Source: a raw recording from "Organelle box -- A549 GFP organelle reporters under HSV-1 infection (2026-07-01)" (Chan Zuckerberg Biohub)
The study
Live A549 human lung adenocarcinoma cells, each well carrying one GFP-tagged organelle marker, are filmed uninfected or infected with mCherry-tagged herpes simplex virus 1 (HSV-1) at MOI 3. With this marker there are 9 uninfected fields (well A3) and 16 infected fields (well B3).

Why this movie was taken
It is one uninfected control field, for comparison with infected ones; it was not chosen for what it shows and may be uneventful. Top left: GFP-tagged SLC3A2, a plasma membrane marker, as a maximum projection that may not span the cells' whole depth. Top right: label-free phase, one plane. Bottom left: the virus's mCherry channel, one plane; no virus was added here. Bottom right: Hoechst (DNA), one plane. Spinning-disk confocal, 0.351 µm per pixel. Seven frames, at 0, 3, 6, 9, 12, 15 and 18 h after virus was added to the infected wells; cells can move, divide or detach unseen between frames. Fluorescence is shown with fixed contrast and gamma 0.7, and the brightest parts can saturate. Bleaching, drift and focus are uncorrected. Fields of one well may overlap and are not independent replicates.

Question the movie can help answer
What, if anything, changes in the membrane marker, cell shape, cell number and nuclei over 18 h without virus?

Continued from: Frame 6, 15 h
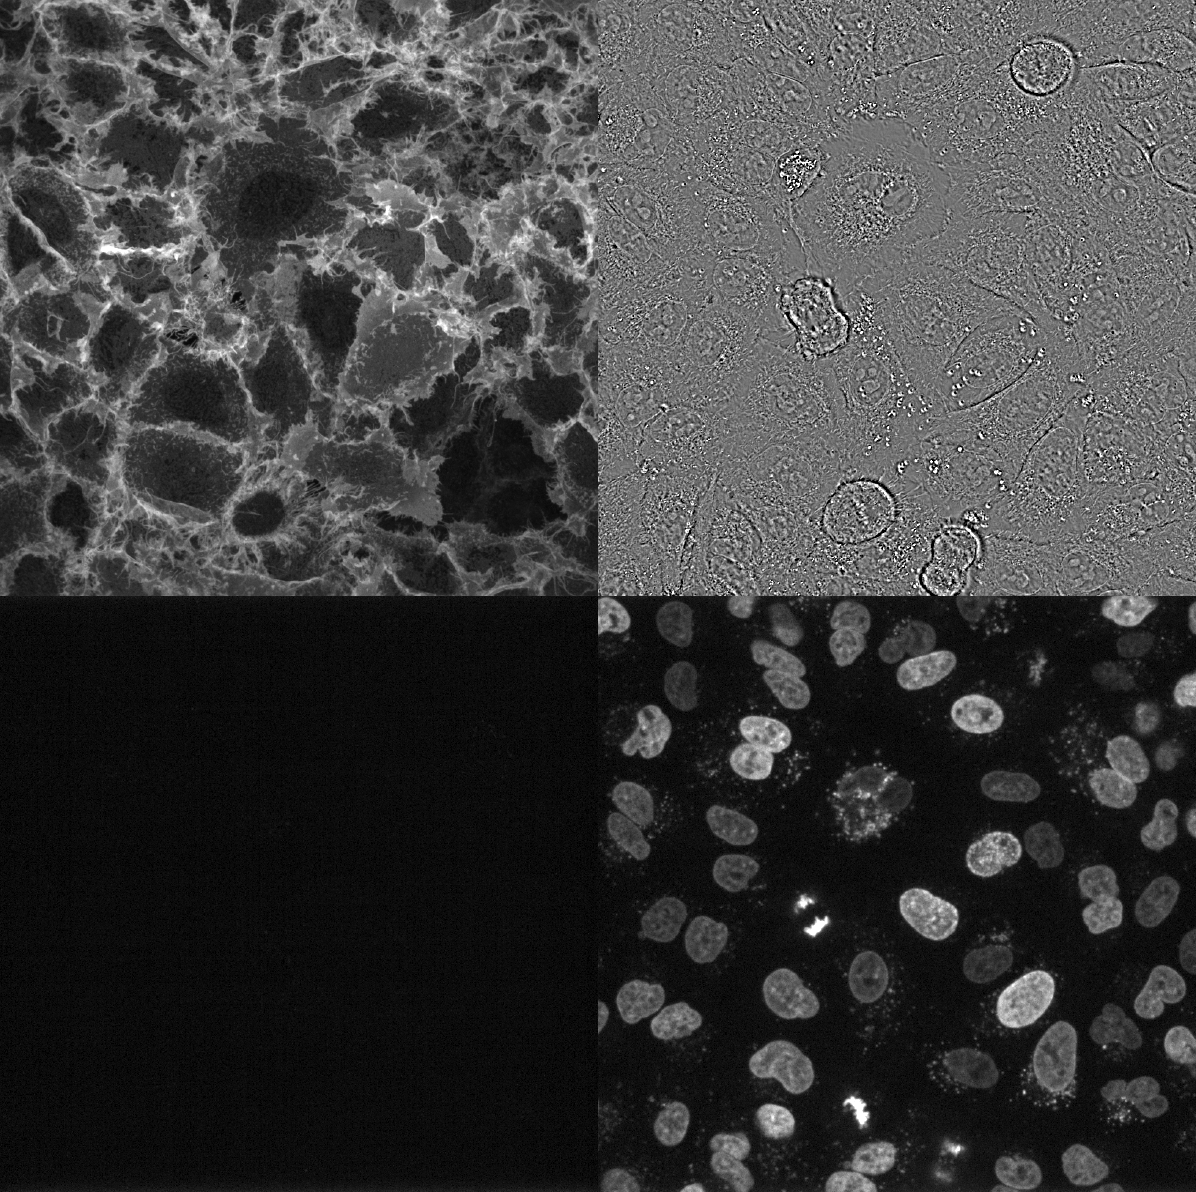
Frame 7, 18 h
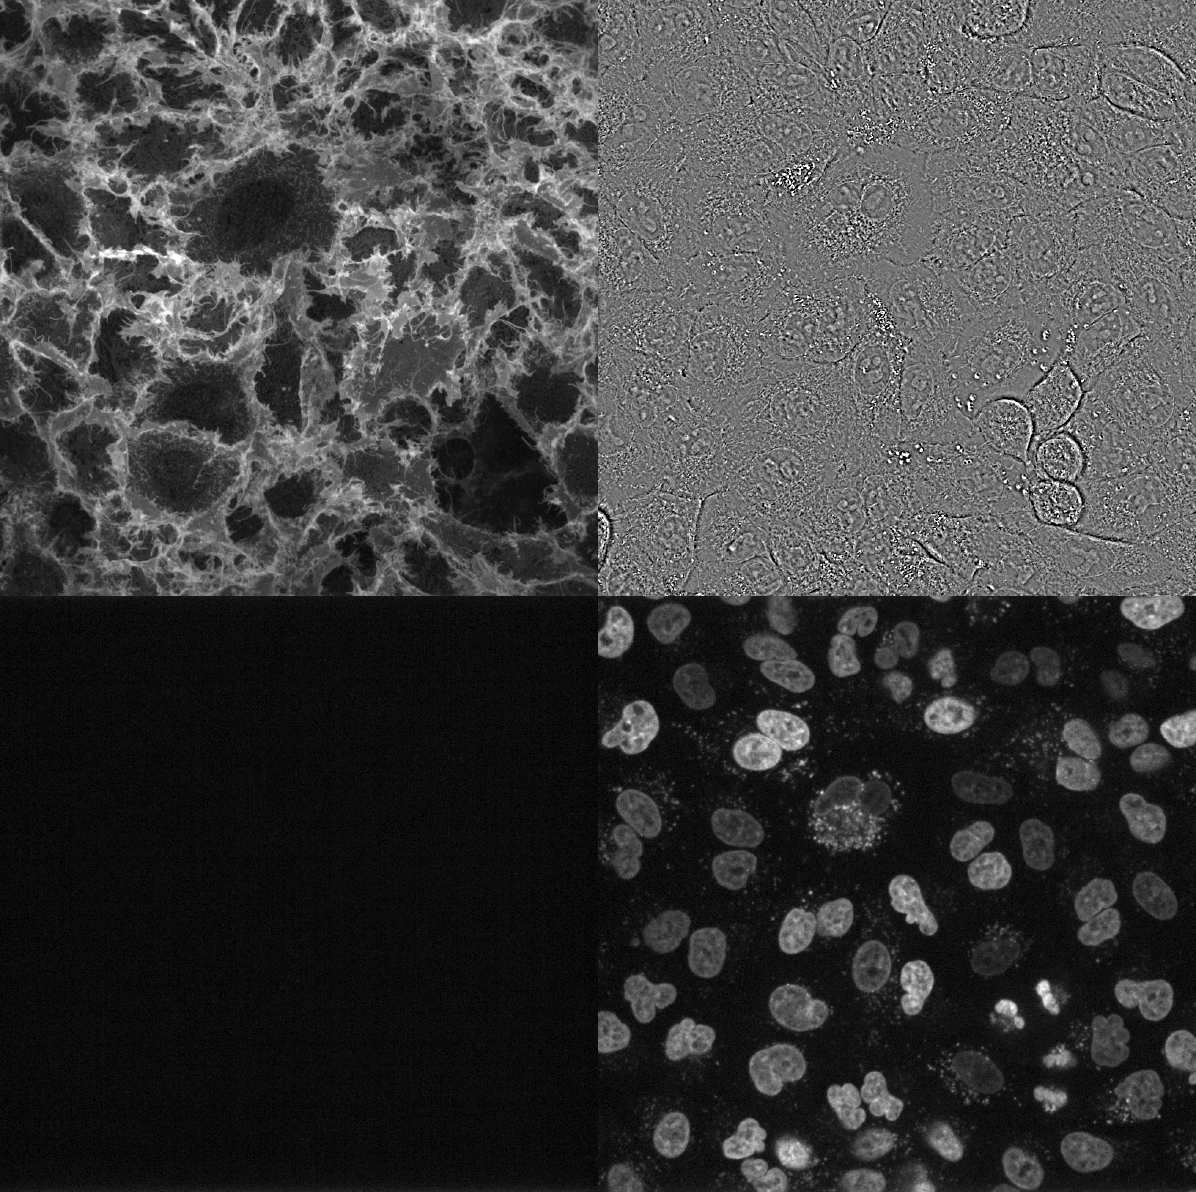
Division continues in the now crowded uninfected sheet: the four cells in mitosis at 15 h have all probably produced daughters. Left of centre, the anaphase masses are now two smooth nuclei. The metaphase plates have given way to a dim pair at upper right and a lobed pair at lower centre, whose lobes probably persist from nuclear reassembly. The coarse-chromatin nucleus right of centre is also a pair, so it was likely in prophase. Two more interphase-looking nuclei have probably divided unseen: a bright, indented one near the centre is replaced by two lobed nuclei, and a bright elongated one near the top by two small compact ones.

At lower right, two interphase-looking nuclei have been replaced by four compact chromatin masses in small round cells, best read as two neighbouring divisions at late telophase or early G1. SLC3A2 is weak around some of these cells, in the part of the sheet that has been dim since 0 h, so low expression is likely. Elsewhere it forms a dense mesh of folds and contacts as cells crowd. A cell cut by the upper edge has rounded, with only Hoechst specks in the plane, so its state is unclear.

The granule-rich body beside the multilobed cell has flattened and lost its tail, while the neighbouring nuclear pair is unchanged. The multilobed cell stays in interphase and mCherry stays dark. In this field without virus, then, rounding is mostly brief and mitotic, nuclei are often lobed, and cell number rises.

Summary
A549 cells make a motile, proliferating epithelial sheet. They spread into free space, round up to divide, then flatten and rejoin their neighbours. SLC3A2 marks the membrane margins, folds and contacts involved. Cell-free gaps covered about 14% of the field at 0 h. Advancing margins cut this to about 3% by 6 h, with little visible mitosis, and to under 1% by 9 h. A cell in interphase at 6 h was in metaphase at 9 h and had become two nuclei in a flattened cell by 12 h, so division and respreading took under 6 h. More cells divided at 12 h and four were in mitosis at 15 h. By 18 h these had probably all produced daughters, several other nuclei had become pairs between frames, and two further divisions were finishing at lower right. The sheet was then essentially closed, with a dense SLC3A2 mesh. One broad multinucleate or multilobed cell never visibly divided.

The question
The movie answers this clearly for this field, but only partly for uninfected cells in general. Nuclei rise from about 43 to 75 (0 and 18 h, counted by eye), by visible division plus an unknown amount of migration. That is near the growth expected from the 21 h between divisions reported for A549 (PMC4964947). Cells spread, then crowd; rounding is mostly brief and mitotic (9, 12, 15 and 18 h). Nuclei are often lobed from the start and change shape within hours. SLC3A2 shifts from discrete outlines (0 h) to a mesh (9–18 h): strongly marked membrane rises from about 22% to 40% of the covered area, while signal over nuclei does not fall lastingly. Projection, overlap and bleaching prevent reading this as changed expression. I see no convincing death, but three-hour gaps could hide it.

Two other control fields also gain nuclei and close their gaps, but each contains a granular or blebbed cell that is round in every frame checked from 0 to 18 h, so lasting rounding occurs without virus. In one infected field, cells shrink apart, gaps grow from 18% to 47%, nuclei hardly increase and mCherry rises from 9 h. Infected fields should be compared at matched cell density.

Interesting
1. The broad multilobed cell stays in interphase while Hoechst puncta beside its nuclei become more numerous and its visible spread area falls, from roughly 2,800 µm² at 0 h to 2,100 at 9 h and 1,800 at 18 h (outlined by hand; neighbours may overlap it). It may be a polyploid, senescent-like cell accumulating dye in lysosomes. The trend is clear in this one cell; the cause is a guess. LysoTracker, DNA content, p21 and β-galactosidase staining would test it.

2. Some newly divided cells have lobed nuclei (lower centre and a probable pair near the centre, 18 h), while others from the same period have smooth ones (left of centre). Both lobed pairs came from indented or bilobed parent nuclei and the smooth pair from an oval one, so lobing may be passed on, or chromosomes may be unevenly gathered during nuclear reassembly. Three divisions cannot separate these. Imaging H2B and lamin every few minutes would show its origin and whether lobes later smooth out.

3. The SLC3A2 mesh thickens as cells crowd, perhaps storing surplus membrane in folds or overlapping protrusions. Closing gaps alone does not explain it: another control field with fewer cells closed its gaps to about 2% without a thicker mesh. The pattern is clear here; its function is uncertain. Z-stacks with a second membrane dye, at several plating densities and with actin inhibitors, would separate folding, overlap and SLC3A2 enrichment.

